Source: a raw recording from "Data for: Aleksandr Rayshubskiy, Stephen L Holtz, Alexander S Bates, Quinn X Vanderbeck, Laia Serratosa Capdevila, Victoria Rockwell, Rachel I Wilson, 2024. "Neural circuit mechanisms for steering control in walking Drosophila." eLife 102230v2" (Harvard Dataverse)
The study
The deposit holds 177 volumetric two-photon trials of the central complex in living Drosophila, inferred to be tethered on a ball, from four experimental and four control flies. Labels suggest GCaMP6f in E-PG compass neurons (60D05), with pump puffs (presumably ATP) meant to activate P-EN1 neurons through the P2X2 channel.

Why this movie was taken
It is one control trial, inferred to carry P2X2 without a P-EN1 driver. Top: green is channel 1 (inferred GCaMP6f), magenta the red detector (source unknown). Bottom: green dF/F of the same field, black-red-yellow-white for 0 to 1.3; F is each pixel's 20th percentile. 250 frames, 0.2421 s each, 0 to 60.5 s. Inferred puffs at 0.3, 8.6, 16.2, 23.5, 30.6, 37.6, 52.4 and 59.7 s; substance, dose and site not recorded. Each frame averages 3 volumes of 16 planes (nominal step 6 µm), so depths overlap. Smoothed, no motion correction: brain movement can change dF/F. This fly's recording is dim, and scattered dF/F mottling is mostly noise. Neuropil, orientation and scale are unknown; walking is not shown.

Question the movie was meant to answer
Does the green signal change over the trial, where, and is any change related in time to the puffs in a control fly?

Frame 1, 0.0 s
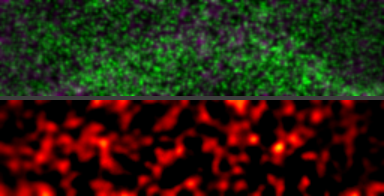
The E-PG compass neurons, which probably carry the GCaMP6f here, link the ellipsoid body to the protocerebral bridge. Work in other flies shows that they hold a heading estimate as a local bump of activity, sustained by recurrent excitation and broad inhibition. When the fly turns, P-EN neurons carry turning-velocity signals and push the bump to neighbouring columns. Calcium entering active E-PG neurites brightens GCaMP, although its decay over hundreds of milliseconds blurs fast firing.

The experiment probably puffs ATP to open P2X2, a cation channel fly neurons normally lack, and so depolarize P-EN1 cells and displace the bump. Without a P-EN1 driver this fly should express little or no channel, so any puff-locked change would point to leaky expression, a direct or sensory effect of the puff, brain movement or the fly's own turning.

Now, just before the first inferred puff, the E-PG population gives only a weak, diffuse calcium-indicator signal, somewhat stronger along a broad, ill-defined band that probably includes labelled neurites. The dF/F peaks are small and scattered, without a coherent bump, and look mostly like noise. The compass may still be active, since a dim bump could be hidden by this noise and the overlapping depths.

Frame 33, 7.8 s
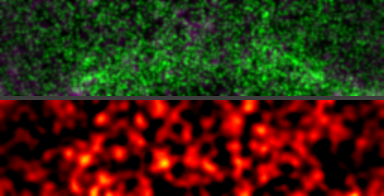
The E-PG population shows no lasting calcium response to the first inferred puff at 0.3 s. About a second later dF/F peaks trace the labelled band's outer edge, but they are gone by 2.7 s and are no stronger than the patches that come and go in other places up to 7.8 s. The tissue explains them at least as well: it lies about 2% of the field's height toward the crest already at 0.0 s, before the puff, and settles back over the first 2 s. No peak persists or travels between neighbouring columns as a displaced bump would.

This fits a control fly whose P-EN1 cells lack P2X2, leaving ATP, if that was puffed, no added channel to open. It is weak evidence, though: delivery is unconfirmed, and noise could hide a small or brief response.

The baseline signal forms a broad shallow arch with a sharp outer edge, stronger flanks and a dark lower middle, and thin labelled processes leave its outer side. This is more likely the upper part of the ellipsoid body ring seen obliquely than the protocerebral bridge: other flies of this series show the same arch continuing into a ring around a dark centre, and 60D05 labels the bridge much more dimly than the ellipsoid body (PMC5440168). The signal is probably standing indicator fluorescence in E-PG neurites.

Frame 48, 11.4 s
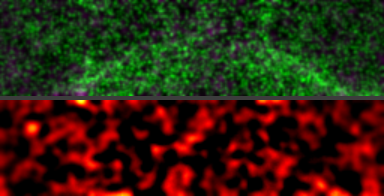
The E-PG population again shows no sustained response after the second inferred puff, at 8.6 s. At 9.0 s dF/F is sparse rather than raised. By 9.7 s several stronger peaks appear, some roughly along the arch and others near its middle, but they fade by 10.2 s and are about as strong as those at 7.8 s, before the puff.

Strong P-EN1 drive would be expected to raise or shift E-PG calcium over neighbouring columns, and GCaMP6f should hold that signal for several hundred milliseconds. Instead, the peaks are scattered and do not move together, so they are probably noise, perhaps with slight brain movement at the arch's edges. Brief peaks about a second after both puffs are a coincidence worth checking at later puffs; a weak sensory or turning-related response remains possible.

The arch persists to 11.4 s with no lasting gain in either flank, consistent with standing fluorescence and no detectable P2X2 effect.

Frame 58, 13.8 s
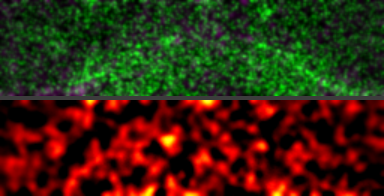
The E-PG population shows no sustained or travelling calcium change in this interval, 2.8 to 5.2 s after the second inferred puff and before the third, so it serves as a sample of background. Strong dF/F peaks still appear: above the far flank at 13.1 s, outside the near flank at 13.4 s, and near the arch's crest at 13.8 s. Each is largely gone or much weaker in the next frame shown, and they jump between distant places rather than passing through neighbouring columns, as a heading bump would during a turn.

The first two lie close to labelled processes outside the arch. The process above the far flank runs down to the crest and has a thicker part that recurs as a faint spot, so it is probably an E-PG neurite or cell body fibre holding standing indicator. Its peak stays within its frame-to-frame scatter, so photon noise is the likeliest source, though brief activity in single neurites cannot be excluded.

Because such peaks arise well away from any puff, those about a second after the first two look less meaningful. A weak, steady bump could still be missed, since dF/F hides constant activity.

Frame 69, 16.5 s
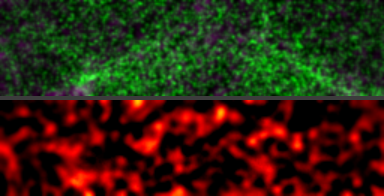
The E-PG population still shows no broad calcium change, and the third inferred puff, at 16.2 s, has had only about 0.3 s to act by the end of this interval. At 16.5 s dF/F is modest near the near flank and crest, within the earlier range. An early, strong rise is therefore not seen, but a slower response cannot yet be judged.

Before the puff, the thick part of the labelled process above the far flank brightens by about a quarter at 14.8 s, leaves a weaker, slightly displaced peak at 15.1 s and is gone by 15.6 s. A calcium rise in one E-PG process is possible, but a peak of this size lasting one sample is not clearly beyond the process's ordinary scatter, so noise or slight movement is at least as likely. It cannot be a puff response.

Small peaks also recur around the near side of the crest, before and after the puff, without growing steadily or travelling. They could be weak local activity, but are too inconsistent to call a heading bump.

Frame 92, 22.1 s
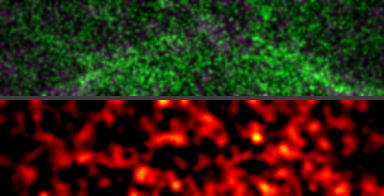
The E-PG population shows no sustained or travelling response to the third inferred puff, now followed to 5.9 s after it. At 17.5 s, 1.3 s after the puff, moderate dF/F patches lie beneath the crest and toward the middle of the arch, but they have broken up by 18.5 s, when the stronger peaks are on the far flank. By 19.4 s most of the field is subdued. The brightest later peaks, on the near side of the crest at 20.2 s and inside the far flank at 22.1 s, are too late and scattered to suggest a direct channel-driven response.

The possible one-second response therefore gains little support: its location is not consistent, and its strength is within the background range. With the frames viewed about a second apart, a brief response could still be missed.

The labelled tissue begins to move slowly. From about 18 s the arch creeps outward, toward its crest side, by nearly 2% of the field's height at 22.1 s, and the red-detector signal moves with it. The process above the far flank remains visible without a matching strong dF/F peak at 22.1 s, supporting standing indicator there.

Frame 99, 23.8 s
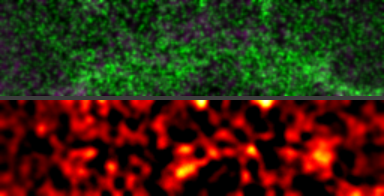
The E-PG population shows no clear response in the first 0.3 s after the fourth inferred puff, at 23.5 s, although it is too early to exclude a slower one. By 23.8 s dF/F is stronger in a compact patch on the far flank and in another beneath the crest. The far-flank patch could be a local calcium rise, but it appears in only one frame.

The crest signal is harder to link to the puff, because a loose cluster was already forming on its near side at 22.8 and 23.3 s. It lies nearer the middle by 23.8 s, but that is too irregular to call a moving bump. Signal at the upper end of the process above the far flank also strengthens from 23.3 s, before the puff, so ATP cannot have started that rise.

Tissue movement contributes. The arch keeps drifting outward, by about 2.5% of the field's height at 23.8 s, and the red-detector pattern drifts with it. Labelled tissue is therefore entering dimmer pixels along the arch's outer edge, which raises dF/F without any firing. The drift began several seconds before the puff. A real response should now persist or spread across columns.

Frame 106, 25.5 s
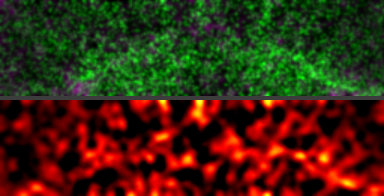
The E-PG population shows no strong or broad calcium response from 0.3 to 2.0 s after the fourth puff, but dF/F now keeps returning to the arch's outer edge. From 24.1 to 25.0 s, peaks recur on the near side of the crest. They form a short chain, then a wider patch at 24.8 s, shrink to two small spots by 25.0 s and are scattered by 25.3 s.

Slow tissue movement probably explains most of this. The arch has drifted outward by about 3% of the field's height, in both detectors, and the averaged dF/F of this interval follows the outer edge, the far flank and the processes rather than the body of the arch. Weak activity in a few E-PG neurites, perhaps from turning, remains possible. Because the drift and similar crest peaks preceded the puff, P2X2 drive is not needed to explain them.

The far-flank patch at 23.8 s neither persists nor spreads. Thin dF/F streaks along that flank at 24.3, 25.0 and 25.5 s largely disappear in between, as expected where a sharp edge moves slightly in a noisy recording.

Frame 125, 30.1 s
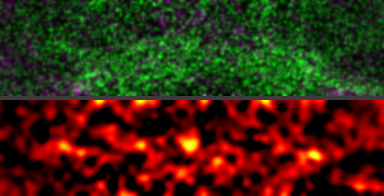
The labelled E-PG tissue reaches its greatest outward displacement so far, and this, rather than firing, probably makes dF/F trace the arch. No clear delayed response to the fourth puff appears, now followed to 6.6 s after it. Between 27.0 and 29.4 s, broken chains recur along both the near side of the crest and the far flank. Photon noise alone would not keep following labelled tissue. The arch lies about 4% of the field's height beyond its early position, the red-detector pattern has shifted equally, and allowing for this shift removes most of the rise along the edge, leaving the body of the arch only a few per cent brighter.

A heading signal should look different. In another control fly of this series, E-PG activity fills one broad patch of the ring and moves round it, instead of thinning along the outer edge on both sides. The strongest crest signal here lies nearer the near flank at 29.4 s than at 28.7 s, then forms a compact patch closer to the middle by 30.1 s, without steady travel. That patch precedes the fifth puff, at 30.6 s, so it must count as baseline when judging the response.

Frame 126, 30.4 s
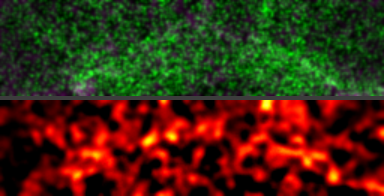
The E-PG population gives no firing change that can be separated from tissue position just before the fifth puff, at 30.6 s, so ATP from that puff cannot be the cause of the present pattern. The compact patch near the middle at 30.1 s is gone one sample later, replaced by weaker, separate peaks beside and above its place. GCaMP6f in strongly active neurites would usually leave some signal after about a quarter of a second, so this patch was probably noise rather than a heading bump.

At 30.4 s dF/F follows much of the arch's outer edge: both flanks, the near side of the crest and the process above the far flank. The tissue still lies about 3 to 4% of the field's height outward of its early position, in both detectors, so labelled edges sit in formerly dim pixels. That explains the outline better than a shared calcium rise, because the body of the arch hardly brightens. This raised, arch-shaped pattern is the baseline for judging the fifth puff.

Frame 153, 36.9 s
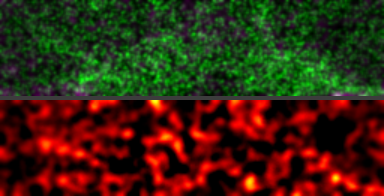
The E-PG population shows no separate response to the fifth puff, at 30.6 s; dF/F keeps the arch-shaped outline that began beforehand. At 31.6 and 32.6 s it follows the near side of the crest and the far flank, with the strongest peak on each side staying in roughly the same place. That persistence makes noise alone unlikely.

Tissue position accounts for it. The labelled tissue is still displaced outward at 31 s and slides about halfway back by 36.9 s, while the outline weakens and breaks up over the same seconds. The paired peaks at 33.5 and 36.0 s both lie closer to the middle. A heading bump in the ellipsoid body would normally be one patch, as in other flies (PMC5440168), so two peaks following the edge suit a displaced edge better.

The process above the far flank is strong near its upper end at 31.6 s, but was already raised before the puff. By 36.9 s the outline has largely gone while baseline fluorescence remains, leaving a quieter baseline for the puff at 37.6 s.

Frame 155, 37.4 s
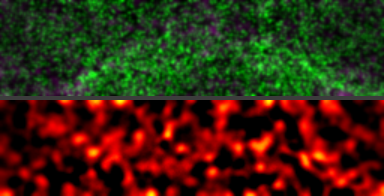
The labelled E-PG tissue is not quite back in place before the sixth puff, at 37.6 s: it still lies about 2% of the field's height outward, and weak dF/F returns to both flanks of the arch. At 37.2 s the far flank forms a thin streak along its outer edge, and by 37.4 s this has split into separate peaks in much the same place. A weaker peak on the near flank also holds its position across both samples.

GCaMP6f decay could carry a small calcium rise between these samples, but the remaining displacement fits better, because the streak follows an edge and the red-detector pattern is also displaced. The patch above the crest at 37.2 s disappears, and another at the far shoulder appears only at 37.4 s, so neither shows a travelling bump. None of this can be due to the coming puff, and similar flank peaks afterwards would not count as a response.

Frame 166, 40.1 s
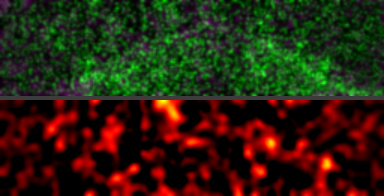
The E-PG population shows no sustained or travelling response to the sixth puff, at 37.6 s, but the whole labelled field starts to dim about 1.9 s after it. At 37.9 s, peaks lie mainly on the near side of the crest and the far flank is weak. By 38.4 s streaks line both sides of the arch, and by 39.1 s this pattern has broken up.

The 0.8 s delay recalls the peaks about a second after the first two puffs, so a weak sensory or turning-related response remains possible. However, the tissue is still displaced outward by about 2% of the field's height at 38.4 s, and edge streaks like these arose before the fifth puff, so movement fits at least as well as calcium entry.

From about 39.5 s the green signal falls steadily, by about 8% over the field at 40.1 s. A direct P2X2 effect should raise E-PG calcium in some columns rather than dim everything, so this is more likely the start of a tissue movement. Whether the puff provoked it is open: no earlier puff was followed by such a fall. The compact far-flank peak at 38.9 s is gone by 39.1 s, faster than GCaMP6f would usually decay, and the patch above the arch at 40.1 s is probably noise.

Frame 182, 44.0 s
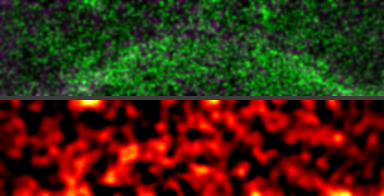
The labelled E-PG tissue makes the largest change of the trial so far, but probably by moving relative to the imaged volume rather than by changing its firing. The dimming that began near 39.5 s steepens after 41 s, and at 42.6 s the field's green signal is about a third below its earlier level: the arch flattens, its outline and the process above the far flank vanish, and dF/F across its middle and flanks falls to the floor. Recovery takes about a second, and by 44.0 s both flanks are sharply outlined again.

Broad inhibition could lower E-PG calcium, but silence alone would not blur the arch's outline. The red-detector signal changes too, fading at the near foot while staying clear above the crest around 42.8 s, which favours tissue displacement, probably in depth. The 44.0 s rise also extends beyond the arch, unlike a heading bump.

Walking or other body movement is a plausible cause. The fall started about 1.9 s after the sixth puff, too slow for direct channel opening, but a startle or other movement set off by the puff cannot be excluded from one event.

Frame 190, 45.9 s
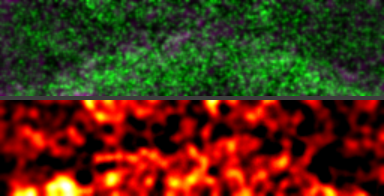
The labelled E-PG tissue is probably still moving rather than generating a new heading signal, although the near foot of the arch now gives the strongest and most persistent local dF/F rise so far. It starts as a streak at 44.2 s, stays in place, peaks at 45.7 s and remains strong at 45.9 s. That is too sustained for noise, and GCaMP6f could report steady firing of a few E-PG neurites this way.

However, by 45.7 s dF/F has fallen to the floor along the outer side of both flanks, just above the feet, and red-detector signal appears outside the far flank. A lowered arch would carry labelled tissue into formerly dim pixels at its foot and out of those above. The weaker, intermittent rise at the far foot fits unequal displacement, but does not exclude local calcium entry. Signals beneath the crest keep changing place, without a travelling bump. The last puff was over 6 s earlier, so a direct ATP effect is unlikely.

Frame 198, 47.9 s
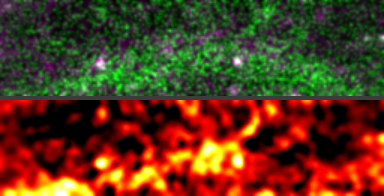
The labelled E-PG tissue is still shifting, and new material enters the imaged volume. The red-detector signal rises by about half over the field between 45.9 and 47.9 s, most strongly in a layer along the arch's outer edge, whereas green rises much less. A compact spot on the outer side of the near flank appears by 46.2 s, is strong by 47.0 s and stays in place. A second appears between the middle and the far flank by 47.5 s, and a third at the field's border beyond the far flank by 47.9 s. The spots are bright in both detectors, so a rise in GCaMP6f calcium signal alone would not explain them. They may be autofluorescent material such as trachea or granules in the tissue around the ring, and their dF/F should not be read as firing.

From 46.9 s dF/F also rises across the middle and along the process above the far flank. That process joined the crest from the start of the trial; its base now leans toward the midline, so its dF/F streak marks labelled tissue in new pixels, although local calcium entry remains possible. The near-foot rise persists while the outer far flank stays low, so movement in depth now seems likely alongside the lowering I proposed at 45.9 s. No puff has occurred for about 10 s.

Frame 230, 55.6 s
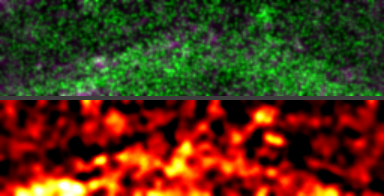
The labelled E-PG tissue seems to have settled into a new position in the imaged volume, and the seventh puff, at 52.4 s, produces no clear separate response. By 53.0 s dF/F is broader across the crest and middle, but this region was already raised at 50.5 and 51.8 s, and it weakens by 54.4 s. A small calcium rise cannot be excluded, yet it neither persists nor travels as a P-EN1-driven bump shift should.

The near-foot rise has now lasted about 10 s and spans the puff almost unchanged, so ATP did not start it. The streak along the process above the far flank recurs in place from 50.5 to 54.4 s and matches the process's new, leaning position in the baseline signal. Tissue around the ring moved a little more before settling: the red-detector signal peaks near 48 s and falls back by 50.5 s to about a third above its early level, the spot between the middle and the far flank is lost after 49 s, and the near-flank spot dims but remains. Steady firing at the near foot remains possible, but displacement explains more of these changes together.

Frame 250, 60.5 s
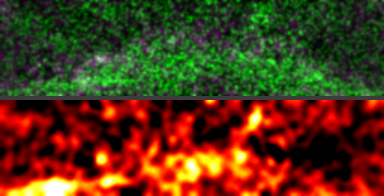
The labelled E-PG tissue keeps its displaced position to the end of the trial, and the eighth puff, at 59.7 s, brings no clear response in the 0.8 s recorded after it. The strongest dF/F near the middle of the arch forms a chain at 57.3 s and a cluster by 58.1 s. That cluster stays in much the same place to 60.5 s, so ATP did not start it. Steady firing of a few E-PG neurites is possible, but the near-foot rise, the low outer far flank, the leaning process above it and the near-flank spot bright in both detectors all persist too, as a lasting tissue shift would predict.

Over the whole trial, green signal changes substantially, mainly after 39.5 s, but no reproducible puff-locked change or travelling bump appears. In another control fly of this series a bump is plain, raising its part of the ring by up to about 80%. A patch a fifth that strong, lasting 2 s, should have stood out here before 39 s. The result fits a control lacking P2X2 in P-EN1 cells. It does not test the compass well, however, because a steady bump, dim signal, movement and unconfirmed delivery could all hide activity or a weak response.

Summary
E-PG neurons link the ellipsoid body to the protocerebral bridge. Work in other flies shows that they hold heading as a local activity bump, which P-EN neurons shift during turns (PMC5440168). Puffed ATP should drive P-EN1 cells only if they carry P2X2, which this control presumably lacks.

Here the presumed GCaMP6f signal formed a dim, broad arch with thin processes leaving its outer side, probably the upper part of the ellipsoid body ring seen obliquely. dF/F peaks were scattered and short-lived up to about 23 s. From about 18 s the tissue drifted slowly outward, by about 4% of the field's height at 27 to 31 s, then partly back by 38 s. Both detectors show this drift, and it accounts for most of the arch-shaped dF/F outline in those seconds. From about 39.5 s the field dimmed, losing about a third of its green signal by 42.6 s, and it recovered within about a second. From about 44 s a strong rise developed at the near foot and persisted to 60.5 s, with later rises across the middle and along one process, and low dF/F along the outer far flank. Red-detector signal also rose, peaking near 48 s. Displacement of labelled tissue probably explains most of this, although steady firing of some E-PG neurites remains possible.

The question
The movie answers this partly. Green signal clearly changes: compare the scattered peaks at 0.0 and 16.5 s with the near-foot, middle and process rises at 60.5 s. Peaks about a second after early puffs varied in place and stayed within background range, and the change after each of the second to sixth puffs was nil or fell within or slightly below what random moments gave. The large dimming began about 1.9 s after the sixth puff, but followed no other puff and lowered the whole field, so it looks like movement; whether the puff provoked it cannot be told from one event. I saw no reproducible response or travelling bump, which fits a control. Movement, dim signal, unconfirmed delivery and only 0.8 s after the last puff could hide weak responses.

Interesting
First, the near-foot rise lasted about 16 s. It could be a steady heading bump in a fly that had stopped turning, but tissue displacement is more likely; in other flies of this series a labelled strand leaves the ring at each foot, and the near one may have moved into view. My confidence in firing is low. Motion-corrected volumes, with a calcium-independent label in the same E-PG cells and walking records, would separate the two.

Second, the labelled tissue moved in two ways: a slow drift and return from 18 to 38 s, and a larger shift from 39.5 to about 47 s that lasted. A change in posture, gut or muscle state could move the brain; I am confident of movement, but not of its cause. Video of the legs, proboscis and abdomen, aligned with displacement measured in three dimensions and repeated puffs, would test this.

Third, no bump was seen, although another control fly of this series shows one broad, moving patch very clearly. This fly may have stood still, expressed little indicator, or held its bump in the part of the ring outside the field; my confidence in any one is low. Walking records and brighter imaging of the whole ring would decide.

